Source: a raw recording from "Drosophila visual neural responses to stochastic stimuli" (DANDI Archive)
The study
The authors change ion channel expression in single cell types of the Drosophila motion-detection circuit and ask how the timing of excitatory and inhibitory inputs sets the speed tuning of motion detection. Mi1 neurons are excitatory medulla inputs to the direction-selective T4 cells (light edges).

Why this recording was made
It is one of many recordings of Mi1 visual responses in control and manipulated flies; the clip was not chosen for what it shows. A living female fly overexpressing the potassium channel slowpoke in Mi1 is imaged in the optic lobe by two-photon microscopy (930 nm). Mi1 cells express GCaMP6f (brighter when calcium rises). One greyscale fluorescence panel. The session used visual stimuli, but what was shown during this clip, and when, is not stored. 195 frames, 0 to 59.69 s, each averaging 4 raw frames (about 0.31 s per frame at the stated 13 Hz; the series header's 3 Hz is taken to be an error), so faster changes are blurred. Fixed contrast, 1 px smoothing, enlarged 2x; scale not recorded. Frames appear already motion-corrected, so black margins and jumps can occur; stripes or uniform flicker are probably stray stimulus light. Bleaching is not corrected.

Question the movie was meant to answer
Does Mi1 fluorescence change over the minute in this fly, and if so, where, when and how fast?

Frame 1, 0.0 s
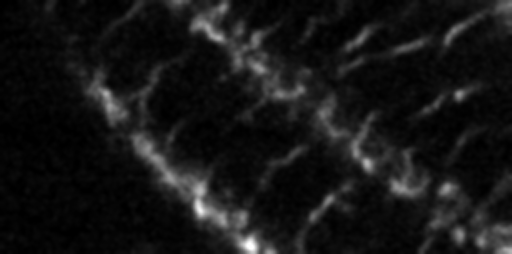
Mi1 neurons carry ON (light-increment) signals down through the fly's medulla, roughly one cell per visual column. From other work, L1 drives them by sign inversion: light reduces L1's inhibitory glutamate release, so Mi1 depolarises, calcium enters, and Mi1 releases acetylcholine onto T4 dendrites in layer M10. T4 combines this excitation with differently timed inhibition to compute direction. Slowpoke is a calcium-activated potassium channel; extra copies should add repolarising current as calcium rises, probably changing the size or timing of Mi1 responses.

Here the Mi1 neurites run in parallel across the layers, in broken stretches because they pass through the optical plane, and branch into two arbor bands. The band facing the empty tissue is probably M9/10, where the axons end and contact T4; the middle band, with its hooked, patchy arbors, is probably M5, and M1 would lie farther along the neurites, mostly out of view.

GCaMP6f is already visible throughout, brightest in a few swellings of the presumed terminal band. One frame cannot separate higher calcium from more indicator or denser membrane there, so this is only a baseline. The test is whether individual columns, or all together, brighten and decay from here; fast kinetics will be blurred by the 0.31 s averaging.

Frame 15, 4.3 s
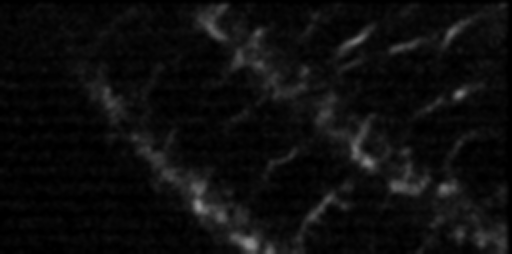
The Mi1 population probably begins a shared fall in calcium here, though movement of the brain may contribute. GCaMP6f holds or rises slightly to about 1.5 s, then dims across many columns in both arbor bands, most clearly between about 2.2 and 3.7 s, and stays low at 4.3 s. The presumed terminals in M9/10 fade strongly, while several neurites beyond the middle band stay relatively bright, so the loss is not a uniform scaling.

If the scene darkened, L1 would release more glutamate, hyperpolarise Mi1 and reduce calcium entry, cutting excitation to T4. A fall lasting a second or more is slower than GCaMP6f decay alone would require. Slowpoke's contribution cannot be judged without a control.

However, some connecting neurites fade or change shape and the image edge shifts, suggesting the optical plane has moved. Recovery with the same arbor shapes would favour calcium. The faint striping that emerges may be stray stimulus light, but does not identify the stimulus.

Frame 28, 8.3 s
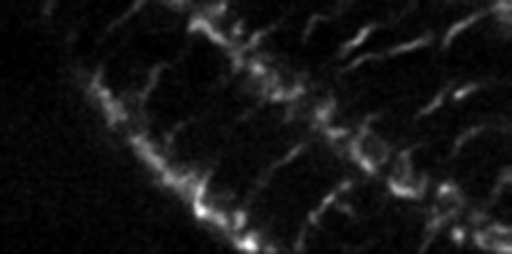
Mi1 calcium probably rebounds across many columns at once, after staying low for about 3 s. GCaMP6f remains dim, with only small fluctuations, until 7.1 s. By 7.7 s both arbor bands have brightened severalfold in places, and they stay bright at 8.3 s. Such a fast, shared rise fits an ON response: light would relieve Mi1 of L1's glutamatergic inhibition, letting calcium enter and increasing acetylcholine release onto T4. Release from a dark period would look the same.

The presumed M9/10 terminals and M5 arbors recover in much the same shapes, which supports calcium, while the neurites beyond M5 change less, perhaps because calcium entry is concentrated at the synaptic arbors. However, the dark image margin and striping disappear with the rise, so the tissue probably moved as well. That makes shape recovery a weaker test than I suggested. By 8.3 s, connecting neurites and a ring-like M5 arbor are clearer, probably from a further small plane shift.

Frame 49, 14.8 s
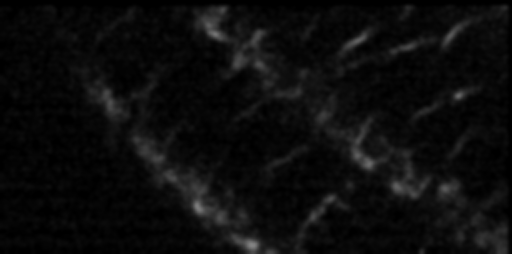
The Mi1 population holds its calcium high for about 4 s and then loses it together. GCaMP6f brightens further from 8.3 to 9.2 s and stays high in both arbor bands until about 12.3 s, without a clear early peak and decay. It falls by almost half between 12.3 and 13.5 s and further by 14.8 s. The total loss from the plateau is about two-thirds in both the presumed M9/10 terminals and M5, and a little over half in the neurites beyond. In other flies, Mi1 answers a light step with a brief peak that settles to a sustained plateau (PMC13211874), so a maintained brighter scene could hold calcium up. Rapidly repeated drive could too, and averaging would blur a short peak. Excitation of T4 probably rises and falls with it.

This second fall comes about 10 s after the first, which hints at a repeating stimulus, though two cycles prove little. The image margin reappears only at about 13.5 s, when the terminals have already lost more than a third of their signal, so calcium loss probably leads and tissue movement may add to it. Faint striping returns from about 12.3 s, as the fall begins; if it is stimulus light, my simple darkening explanation becomes less secure.

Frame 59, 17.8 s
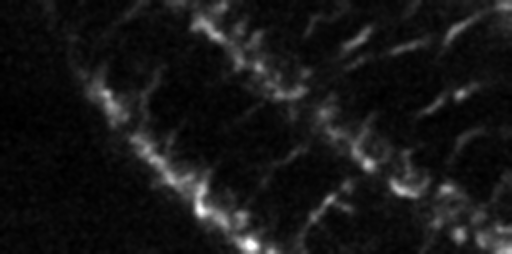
Mi1 calcium stays low for most of this interval, then rebounds across many columns together. GCaMP6f shows only small fluctuations until 16.9 s. At 17.2 s the presumed M9/10 terminals have risen by about 40% while M5 has barely moved, and by 17.8 s the terminals are nearly three times and M5 more than twice their low level. The neurites beyond M5 gain about 60%, so they change less but are not exempt. Calcium entry concentrated at synaptic arbors would explain that pattern; a uniform light artefact would not. Released acetylcholine would again excite T4.

This rise follows the previous one by about 10 s, matching the spacing of the falls, so an externally timed, repeating stimulus is now more likely than spontaneous activity. The striping and image margin disappear at 17.2 s, in the same frame as the first rise in the terminals, so the tissue shift and the brightening cannot be separated in time here. If the stripes are stimulus light, Mi1 is low while a pattern plays and rises when it ends, perhaps on return to a brighter background; simple darkness is then less likely than I first proposed. Finer arbor detail at 17.8 s still allows some plane change.

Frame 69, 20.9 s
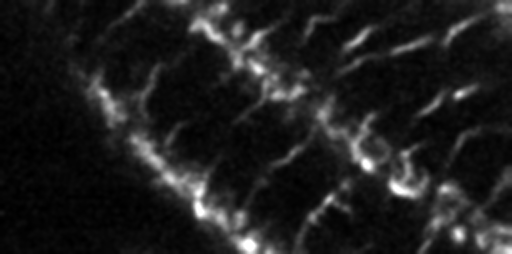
The Mi1 population keeps its calcium high for about 3 s after the rebound, so T4 probably continues to receive elevated cholinergic drive. GCaMP6f in the presumed M9/10 terminals creeps up by about a quarter between 17.8 and 20.9 s rather than peaking and decaying. The earlier high phase had a similar slowly rising plateau, which favours a sustained or rapidly repeated input over a single brief flash. The extra slowpoke current evidently does not end the elevation on this timescale, but whether it limits its size cannot be told without a control.

The M5 arbors and the neurites on both sides of them brighten more than this, M5 by about two-thirds and the neurites beyond it by about half, unevenly and most clearly at 20.9 s. Thin connecting neurites and the ring-like M5 arbor also become traceable, and the compartments mostly flicker together, so a small plane shift probably explains much of this; an added calcium rise in M5 remains possible. If the roughly 10 s cycle is real, the next fall should begin near 22–23 s.

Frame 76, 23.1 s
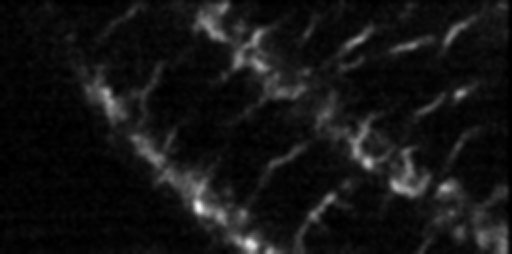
Mi1 calcium begins a third shared fall, close to the predicted 22–23 s. GCaMP6f stays high through 22.5 s with only modest fluctuations, then drops at 22.8 and 23.1 s, by about a third in both the presumed M9/10 terminals and the M5 arbors. Falls near 2.5, 12.6 and 22.7 s make an externally timed cycle of about 10 s considerably more convincing.

Faint striping is already present from about 22.2 s, while Mi1 is still bright. If it is stimulus light, a pattern starts just before calcium drops, probably because the new input reduces Mi1's excitation or increases its inhibition. Calcium clearance and GCaMP6f unbinding would then set the decay over several hundred milliseconds, and excitation of T4 should be falling.

Tissue movement contributes too. At 22.8 s M5 and the neurites beyond it have already lost about a quarter of their signal, the terminals only about a seventh, and by 23.1 s the neurites are down by as much as the terminals. The image margin returns at 22.8 s, and the ring-like M5 arbor and nearby branches lose detail, so this first step is not selective for synaptic arbors and a plane shift probably supplies part of it. The fall looks incomplete at 23.1 s.

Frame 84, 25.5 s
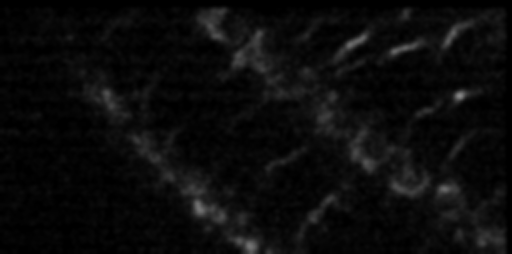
Mi1 calcium completes its third shared fall, perhaps in stages. GCaMP6f declines by about a quarter from 23.1 to 23.7 s, nearly holds until about 24.6 s, then drops steeply by 25.2 s and a little more by 25.5 s. This happens along the whole presumed M9/10 terminal band and most of M5, so T4 has probably lost much of its Mi1 excitation.

The decline takes nearly 3 s, so the several-hundred-millisecond decay I proposed cannot explain it alone. Input to Mi1 may linger or be withdrawn in steps, perhaps as a pattern changes. However, the hold is only slightly larger than ordinary frame-to-frame fluctuation. Slowpoke's part remains unknown.

The neurites beyond M5, including one beaded process, have already lost about half their plateau signal by 23.7 s. They recover somewhat during the hold and then dim again by roughly a quarter to a third across the steep drop, while the terminals lose about 40%. The greater loss in the terminals favours calcium, but the shared timing does not. The image margin widens and M5 arbors take on blurrier, more rounded outlines from 24.6 s, so a plane shift may help create the apparent hold and exaggerate the second step.

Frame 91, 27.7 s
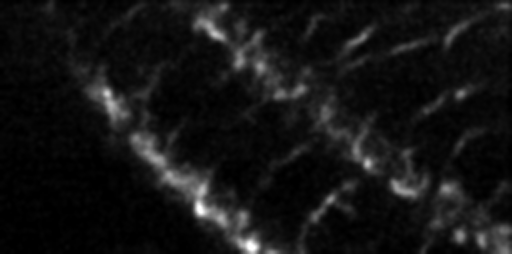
Mi1 calcium rebounds a third time across many columns together. GCaMP6f stays low with small fluctuations until 27.1 s, then climbs steeply at 27.4 and 27.7 s, so acetylcholine release onto T4 is probably recovering. Rises near 7.5, 17.5 and 27.4 s make an external trigger about every 10 s very likely. The low phase was shorter this time because the fall was slow, yet the rise kept its schedule. Falls have also begun on schedule, so both turning points are probably set by the stimulus, and only the course of the fall varies. Extra slowpoke does not prevent the fast rebound.

The presumed M9/10 terminals double by 27.4 s in nearly unchanged shapes, M5 less so, while the neurites beyond M5 barely change; this favours calcium entry at synaptic arbors, greatest in the terminals. By 27.7 s M5 branches and fine neurites are sharper and the image margin has gone, so a plane shift probably adds to the later gain. The striping also fades around the rise.

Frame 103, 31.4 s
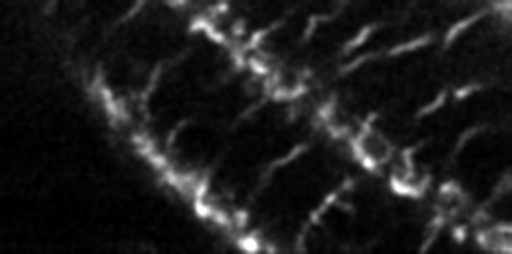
The Mi1 population keeps its calcium high for almost 4 s after the third rebound, so T4 probably still receives elevated cholinergic drive. GCaMP6f in the presumed M9/10 terminals climbs slowly, by about a fifth above its 27.7 s level, with no clear peak and decay. This is the third such plateau, so the sustained high phase is a repeatable feature of the cycle, and extra slowpoke does not end it within seconds.

The M5 arbors lag behind the terminals. They brighten unevenly by about 70% from 27.7 to 31.4 s, and the same lag followed the previous rise. A slower calcium build-up in M5 could explain it, but the neurites beyond M5, which changed least with the fast rises, brighten by about 80%, and the ring-like M5 arbor sharpens. The tissue is therefore probably settling into a better plane after each rise, with any true M5 calcium gain unresolved. On the 10 s schedule, calcium should fall again near 32–33 s.

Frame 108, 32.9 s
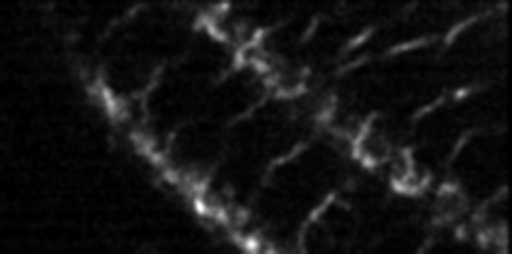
Mi1 calcium begins its fourth shared fall on the predicted schedule. GCaMP6f stays high until about 32.3 s, softens slightly at 32.6 s in the presumed M9/10 terminals and M5, then drops clearly across many columns at 32.9 s. Onsets near 2.5, 12.6, 22.7 and 32.7 s make an external trigger every 10 s very likely, so excitation of T4 is probably starting to decline again.

Faint striping returns by about 32.3 s, just before the main drop, as in the previous cycle. If it is stimulus light, the pattern's start probably withdraws excitation from Mi1 or adds inhibition, with calcium clearance and GCaMP6f unbinding setting part of the lag.

The drop is not selective for synaptic arbors: the terminals, M5 and the neurites beyond M5 are each about 30% below their plateau at 32.9 s, as in the first step of the previous fall. The image margin returns and the ring-like M5 arbor loses its outline at the same moment, so a plane shift probably exaggerates that step. The terminals remain well above their earlier low, so the fall is unfinished.

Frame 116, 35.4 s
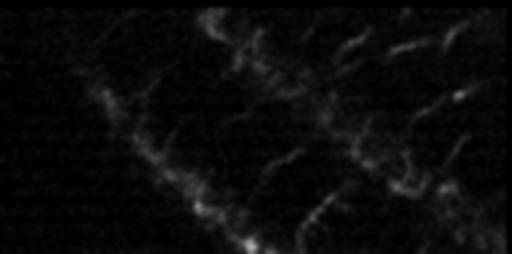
Mi1 calcium nearly completes its fourth shared fall, again more slowly than a single quick clearance. After the first drop, GCaMP6f nearly holds from 33.2 to 33.8 s, then declines progressively along the presumed M9/10 terminals from 34.2 s and is low by 35.4 s, with M5 following. Mi1's excitation of T4 has therefore probably weakened over about 2.5 s. The brief hold resembles that of the third fall, but ends earlier and gives way to a more gradual decline. Lingering or intermittent input to Mi1 could produce it, because calcium clearance and GCaMP6f unbinding alone should not pause; but a hold this small could also be ordinary fluctuation.

The terminals keep much the same outline as they dim. Between 32.9 and 34.8 s they lose about a third of their signal, while the neurites beyond M5, including the beaded one, lose little more than a tenth, which favours a calcium loss in the synaptic arbors. Those neurites dim more clearly at 35.1 and 35.4 s. The image margin widens at about 34.5 s, midway through the decline, so tissue movement probably contributes to its second half.

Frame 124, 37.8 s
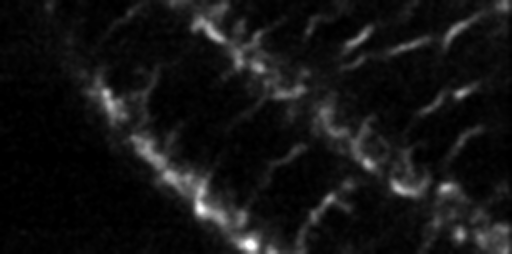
Mi1 calcium rebounds a fourth time, on schedule. GCaMP6f in the presumed M9/10 terminals settles to its floor by about 36 s and only flickers there until 37.2 s. By 37.5 s the terminals have more than doubled along the whole band, and acetylcholine release onto T4 is probably recovering. Rises near 7.5, 17.5, 27.4 and 37.3 s point strongly to a fixed stimulus change about every 10 s. Quick relief from L1's glutamatergic inhibition would explain a rise much faster than the fall, although GCaMP6f also reports rises faster than falls.

This rise separates calcium from movement only partly. At 37.5 s the terminals are about 2.4 times and M5 about 1.8 times their low level, while the neurites beyond M5 have gained about a third, so the synaptic arbors lead. But the image margin has already shrunk to a thin edge at that moment, so the tissue is moving back as the calcium rises. By 37.8 s the margin has gone, and M5, its ring-like arbor and those neurites sharpen, so a plane shift probably adds to that later gain.

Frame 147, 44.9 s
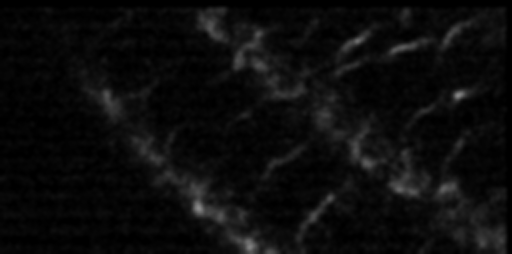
The Mi1 population keeps its calcium high for about 5 s after the fourth rebound, then loses it together a fifth time, on schedule. GCaMP6f in the presumed M9/10 terminals climbs slowly from 37.8 to 42.5 s, starts down at 42.8 s, and has lost more than half its signal by 43.7 s, so T4 is probably losing cholinergic drive again. This fall begins about 10 s after the last, strengthening the case for an external trigger. The signal levels off briefly between 43.7 and 44.3 s before falling further by 44.9 s. Short holds have now appeared in several falls, but each is close to ordinary fluctuation, so staging is not established as a property of Mi1.

M5 again gains more brightness during the plateau than the terminals do, as in earlier cycles. The start of this fall favours calcium loss: by 43.1 s the terminals have lost over a third and the neurites beyond M5 less than a fifth, while the image margin is still absent. The margin is narrow at 43.7 s, when the ring-like M5 arbor is still traceable, and widens by 44.9 s, so movement may add to the later dimming. Striping returns as the fall begins.

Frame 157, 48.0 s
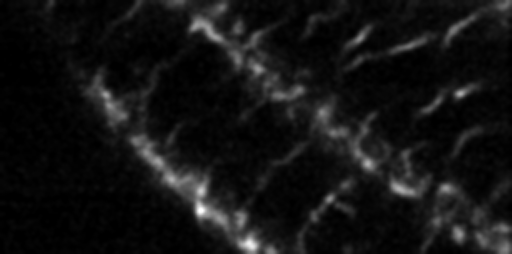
Mi1 calcium rebounds a fifth time, again on schedule. GCaMP6f in the presumed M9/10 terminals reaches its floor by about 45.2 s and only flickers there until 47.1 s, so the fifth fall took roughly 2.5 s in all. The terminals brighten along the whole band by 47.4 s and strongly by 47.7 s, so acetylcholine release onto T4 is probably recovering. Rises about 10 s apart through five cycles are too regular for spontaneous activity to be likely; a timed stimulus change that relieves Mi1 of L1's glutamatergic inhibition fits better.

The first step at 47.4 s is probably calcium: the terminals gain about three-quarters and M5 about a third, while the neurites beyond M5 barely change and a thin image margin is still present. The striping has already faded by then. By 48.0 s the margin has gone, and the ring-like M5 arbor and fine connecting neurites sharpen, so a plane shift again inflates the later gain, especially in M5.

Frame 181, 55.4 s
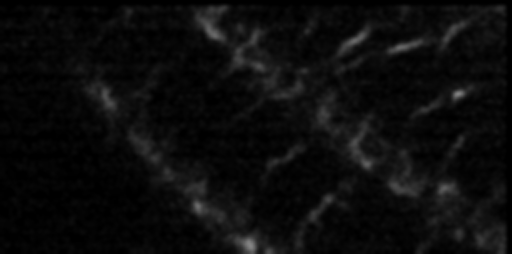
The Mi1 population holds its calcium high for nearly 5 s after the fifth rebound, then loses it together a sixth time, on schedule. GCaMP6f in the presumed M9/10 terminals climbs slowly alongside M5 and stays high through 52.3 s. It begins to fall at 52.6 s, has lost almost half by 53.2 s, and then declines more slowly to its low by 55.4 s, so T4 is probably losing cholinergic drive again. The fall slows smoothly without a clear hold, so a staged decline is not a constant feature of the cycle.

Faint striping returns at 52.3 s, just before calcium drops. At 52.9 s both synaptic bands are about a quarter below their plateau, the neurites beyond M5 about a fifth, and the image margin is still absent, so the first step is probably calcium loss. The ring-like M5 arbor remains traceable at 54.2 s and several neurites beyond M5 stay comparatively bright, which also favours calcium, although the margin that appears from about 53.2 s means movement may add to the later dimming.

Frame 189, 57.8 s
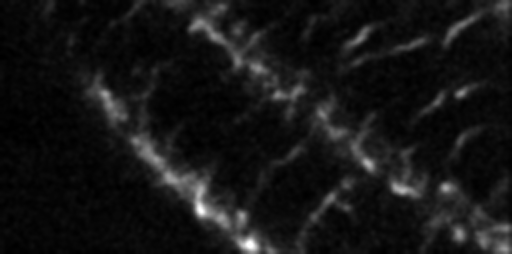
Mi1 calcium rebounds a sixth time, on schedule, so acetylcholine release onto T4 is probably recovering. GCaMP6f in the presumed M9/10 terminals only flickers near its low level until 56.9 s, brightens along the whole band by 57.5 s and gains strongly again by 57.8 s. Six rises about 10 s apart make an external trigger hard to doubt. The likeliest cause is still a timed stimulus change that relieves Mi1 of L1's glutamatergic inhibition, and the striping has faded by the rise.

Calcium and movement separate less cleanly here, because the image margin is already gone at 57.5 s. Still, at that point the terminals gain most and M5 less, while the neurites beyond M5 barely change and the beaded one even dims slightly, which favours calcium entry at synaptic arbors. By 57.8 s M5 and fine connecting neurites also sharpen, so a plane shift probably adds to that second step.

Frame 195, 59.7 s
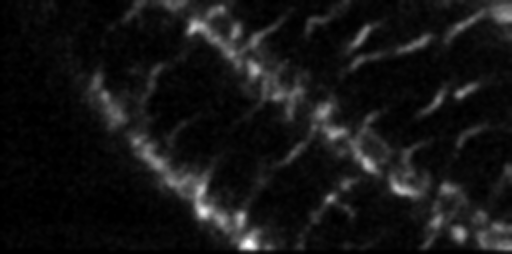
The Mi1 population stays elevated after the sixth rebound, so T4 probably still receives raised cholinergic drive, but the signal is less steady than in earlier high phases. GCaMP6f in the presumed M9/10 terminals is highest around 58.5 s, slips about 30% below that peak by 59.4 s and recovers partly at 59.7 s.

This is probably not a selective easing of calcium entry at the terminals. M5 and the neurites beyond it rise, dim by the same third or so, and recover together with the terminals, and an image margin appears from 58.2 s on the edge opposite to the one that darkens in the low phases. The tissue has therefore shifted the other way, and a plane change can explain much of the shared dip. Mi1 does settle from an early peak to a plateau after light onset in other flies (PMC13211874), so some true adaptation may be hidden here; no control separates that from slowpoke's current.

The movie ends before the next fall, expected near 62–63 s. Six shared cycles about 10 s apart, with fast rises and slower falls, make external timing very likely, though the stimulus remains unidentified.

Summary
Mi1 neurons relay light increments through the medulla to T4. From other work, light relieves Mi1 of L1's glutamatergic inhibition, calcium enters, and acetylcholine release excites T4.

In this fly, Mi1 calcium, reported by GCaMP6f, probably alternates between high and low states across many columns together. Falls begin near 2.5, 12.6, 22.7, 32.7, 42.8 and 52.6 s. Rises come near 7.4, 17.3, 27.4, 37.4, 47.4 and 57.5 s and are mostly complete in the presumed M9/10 terminals within about 0.6 s. The falls take about 2 to 3 s; the third and fourth are the slowest, and the brief holds within some falls are barely larger than ordinary fluctuation. Complete high phases usually form slowly rising plateaus of about 5 s. Between states, the terminals and M5 change about threefold and the neurites beyond M5 about twofold; the terminals rise first. T4's excitation probably follows this cycle.

The regularity points to a timed stimulus. Recurrent tissue movement probably exaggerates the changes, especially in M5 and the neurites, and probably explains much of the dip after 58.5 s, which all compartments share.

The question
Yes: Mi1 fluorescence changes about every 10 s, in the presumed M9/10 terminals and M5 across the visible columns, with fast rises and slower falls. The movie answers where and when fairly clearly, but how fast only partly, because 0.31 s averaging blurs the onset and movement distorts the amplitude. The bright frames at 17.8 and 31.4 s against the dim frame at 44.9 s show the two states. Two observations best support calcium. In the first bright frame of four rises (7.4, 27.4, 47.4 and 57.5 s), the terminals roughly double while the neurites beyond M5 barely change. At 43.1 s the terminals have already lost over a third of their signal before the image margin returns. The stimulus is unidentified. A single recording of a control fly in the same dataset shows a similar 10 s alternation, so overexpressed slowpoke is not needed to produce it; one clip cannot show whether slowpoke changes its size or speed. No steady bleaching trend is obvious.

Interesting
1. In all six cycles the striping begins shortly before or as calcium falls, and fades as it rises; the control fly shows the same opposite phase. If the stripes are stimulus light, the pattern may suppress Mi1 from a raised tonic level set by a brighter background. I am confident of the association, but not of the cause. Record the stimulus timing and compare dark, grey and moving patterns at matched mean luminance.

2. The presumed terminals rise before M5, and both swing more than the neurites beyond, so calcium entry may be concentrated at synaptic arbors and release sites, where slowpoke could act locally. Confidence is moderate for the first rising frame and low for the full amplitudes, because the neurites also double and a plane shift affects thin neurites and broad arbors differently. Image volumes with a calcium-insensitive red marker in Mi1, in control and slowpoke flies.

3. The tissue shifts repeatedly around the calcium transitions, perhaps because the fly moves its head, muscles or legs in response to the stimulus. In several falls the shift is detected about a second after calcium starts to drop, so it is unlikely to be the sole cause of those falls. The recurrence is clear, but its cause is a guess. Film the fly during imaging, and test whether the shifts persist when the stimulus is hidden or the muscles are immobilised.

